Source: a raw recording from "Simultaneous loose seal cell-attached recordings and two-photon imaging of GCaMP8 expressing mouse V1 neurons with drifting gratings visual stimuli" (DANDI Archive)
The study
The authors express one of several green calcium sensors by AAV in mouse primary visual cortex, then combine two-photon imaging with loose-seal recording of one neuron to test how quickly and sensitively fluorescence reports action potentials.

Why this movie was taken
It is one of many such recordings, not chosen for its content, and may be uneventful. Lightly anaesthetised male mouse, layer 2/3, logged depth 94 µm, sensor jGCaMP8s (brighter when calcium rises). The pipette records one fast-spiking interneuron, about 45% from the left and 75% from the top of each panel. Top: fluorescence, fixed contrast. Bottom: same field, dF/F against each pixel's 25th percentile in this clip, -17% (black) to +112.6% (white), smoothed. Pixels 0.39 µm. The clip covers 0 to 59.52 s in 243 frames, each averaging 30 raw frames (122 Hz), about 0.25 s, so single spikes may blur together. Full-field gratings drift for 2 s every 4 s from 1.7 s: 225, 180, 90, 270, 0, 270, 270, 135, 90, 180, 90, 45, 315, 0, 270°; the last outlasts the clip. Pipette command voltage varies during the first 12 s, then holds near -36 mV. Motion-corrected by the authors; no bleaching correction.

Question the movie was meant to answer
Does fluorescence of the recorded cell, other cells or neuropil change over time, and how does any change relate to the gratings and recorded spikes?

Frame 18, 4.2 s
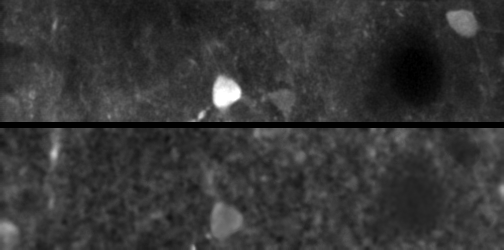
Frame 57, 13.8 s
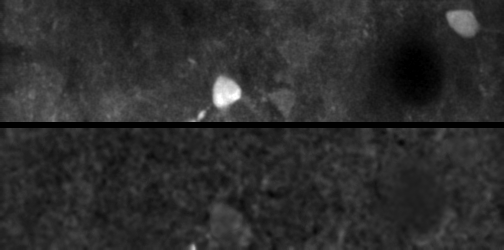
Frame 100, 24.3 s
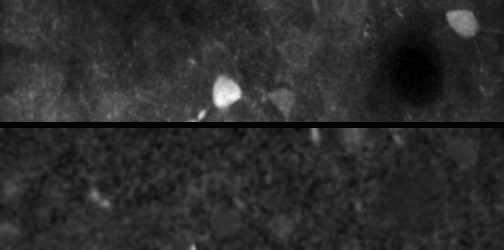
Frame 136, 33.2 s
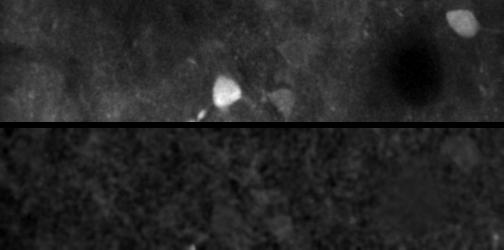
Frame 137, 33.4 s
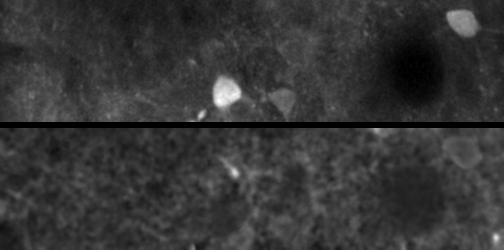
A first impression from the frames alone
Candidate off-responding ensemble: the same soma and the same vertical process load about half a second after several offsets. Frames: the neuron that peaks at 56.6 s occupies a spot that is also raised at 8.4 s and weakly at 4.2 s. The vertical process is lit at 4.2, 8.4, 20.2 and 56.1 s. These times are 0.4 to 0.7 s after the ends of the 225, 180, 0 and 0 degree gratings. The process is also active at 6.6 s during 180 degrees, and I do not see it clearly at 24.3 s (after 270) or 40.3 s (after the second 180). Inference: some of the post-offset neuropil peak may come from specific neurons that respond to grating removal, perhaps after particular directions, instead of from a uniform wave. Responses to stimulus offset are known in visual cortex.

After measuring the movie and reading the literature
Post-grating flashes are real, not an offset ensemble
Bright events follow the end of some moving-stripe stimuli, but the cell body fired strongly after only 1 of 14 and the side branch, bright after 3 or 4 of 14, also responds while stripes are on, so this one-minute clip does not show a group of cells that signals stimulus removal.

The tests that would establish an offset ensemble either came out against it or cannot be run on one minute. Averages by direction over the session are missing. Within the clip, the neuron exceeds 3 SD after 1 of 14 offsets and the process after 3 or 4 of 14, depending on the mask; both do so together once.

The flashes themselves are real. The neuron lies just above the recorded interneuron. At 56.7 s, 1 s after a 0° grating ended, its body and dendrites rose 41% above surrounding neuropil, 8.2 SD. Its shape is cellular, registration error is at most 0.25 px, and a neighbouring soma kept its sharpness. Averaging to 0.25 s blurs latency but does not create such shapes. Fainter copies follow the first two gratings, but there is nothing after the other 0° grating, and the shape also appears weakly during 135°.

The vertical process peaks after 225, 180, 0 and 0°, as described. It is also active during gratings: at 6.5 and 7.5 s (180°), 18.1 s (0°), 22.8 s (270°) and twice in the second 180°; after 225° its rise began before the offset. Across trials, it rises from late grating to post-offset in 5 of 14, no more than shifted data (p 0.43-0.45). Against my reading, 3 of its 4 strong post-offset peaks exceed the grating peak with the narrower mask, so an added offset component remains a serious rival. An apparent 0/180° preference was largely lost when the trial that defined the mask was left out, and I withdraw it. Factorisation suggests two overlapping structures.

The two structures are almost uncorrelated before the last offset (r 0.09), so the ensemble rests on one event. That event coincided with the second-largest neuropil peak and a tied maximum of interneuron spikes. Yet the largest neuropil peak, at 29.1 s, recruited neither strongly, so a population wave is not shown to be the cause. What drove the 56 s event is untested.

Five other movies show other fields and cannot repeat this pair. Local events are more numerous after offset than onset in 5 of 5, significant in 1 of 5 uncorrected, and not in the main movie; offset-preferring patches exceed shifted data in 0 of 6, by a weak test.

The source passages read contain no offset analysis. The nearest paper opened, PMC4537103, calls the OFF response well known and describes late orientation-selective reactivation after brief flashes in awake mice. Nothing here is established beyond that; the process deserves only a check over the remaining session.

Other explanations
1. Process carries a grating response plus a direction-dependent post-offset response (about 28%). For: post-offset peaks after 225, 180, 0, 0°; 3 of these 4 exceed their grating peak (narrow mask). Against: of 2 180° trials both fall from grating to post-offset; no mean gain over 14 trials; count p 0.16. 
2. Offset-selective ensemble including the soma (about 4%). For: weak soma rises after 225 and first 180°, strong after last 0°. Against: soma above 3 SD in 1 of 14; nothing after the other 0° or second 180°; some during-grating match; no correlation with the process outside one event. 
3. Grating-cycle following, third peak after offset. Overlaps the best explanation, so not scored separately. For: process peaks near 0.8, 1.8, 2.7 s for 225 and first 180°. Against: jittered-trial test p 0.33; 4 samples per s. 
4. Recruitment by large population waves alone (about 5%). For: raw soma-neuropil correlation 0.81; 56 s coincidence. Against: larger wave at 29.1 s did not recruit them. 
5. Neuropil contamination (about 2%): compact shapes, 41-46% above surround argue against. 
6. Motion, focus or display artefact (about 1%): shifts and neighbour sharpness argue against; axial shift not fully excluded.

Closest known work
Nearest opened: PMC4537103 (passages). Mouse V1 L2/3 neurons reactivate hundreds of ms after a flashed grating, orientation-selectively; it separates this from 'the well-known OFF response'. Same: area, layer, post-stimulus activity depending on orientation. Differs: awake, 17-50 ms flashes, about 2 s long; late LFP activity not evident above 200 ms flashes, so 2 s drifting gratings lie outside it. What is left as new: nothing established; only a possible fine process with both grating and post-offset responses for some directions.
PMC5519560 (opened, passages): gratings drive coherent neuropil in mouse V1 L2/3 under light anaesthesia. Same: coherent neuropil and its relation to cells. Differs: 0.5-0.6 s gratings; no offset cells found in passages.
PMC9072422 (opened, passages): V1 cells preferring light increase or decrease cluster. Same: OFF-driven V1 cells. Differs: luminance, not grating-to-grey offset.
PMC4338011 (opened, passages): isoflurane increases ensemble correlation, reduces direction selectivity; no offset analysis seen.
PMC10849505 (opened, passages): L2/3 activity at omitted stimuli after training; the offset passages seen concern response delay. Differs: learned sequence.
PMC8918919 (opened, no offset passages): tuned thalamic axons in V1, relevant only if the process is an axon.
PMC2441438 (not opened, abstract): OFF responses after short stimuli in ferret areas 17/18. PMC12369306 (not opened, abstract): rebound spiking after optogenetic inhibition in anaesthetised mouse V1.

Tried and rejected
Tests the claim needs and their outcome: (a) offset gain of soma and process over 14 trials: not shown (process p 0.43-0.45, soma p 0.21; earlier Wilcoxon p 0.33 and 0.06); (b) independence of soma-process pairing: fails outside one event (r 0.09); (c) tuning with mask trial left out: not robust; (d) comparison with large neuropil waves: largest wave recruited neither; (e) whole-session averages and waves without an offset: cannot be run here. 
Field-wide block test is weak: on-grating blocks also failed to exceed the null in the main movie (35 vs 95% level 47) because the shared signal was regressed out, though the process block is recovered at onset (t 3.5-3.7; offset -0.8 and -1.3; soma offset 0.3-0.4). First event histogram was biased by the dark vessel and replaced in a check. 1-Hz locking negative. Factorisation suggested two structures; components chosen from the same data. My first claim of 0/180° process tuning is withdrawn. Searches 12, 13, 17-19, 22, 23, 28, 29, 35 found no direct match.

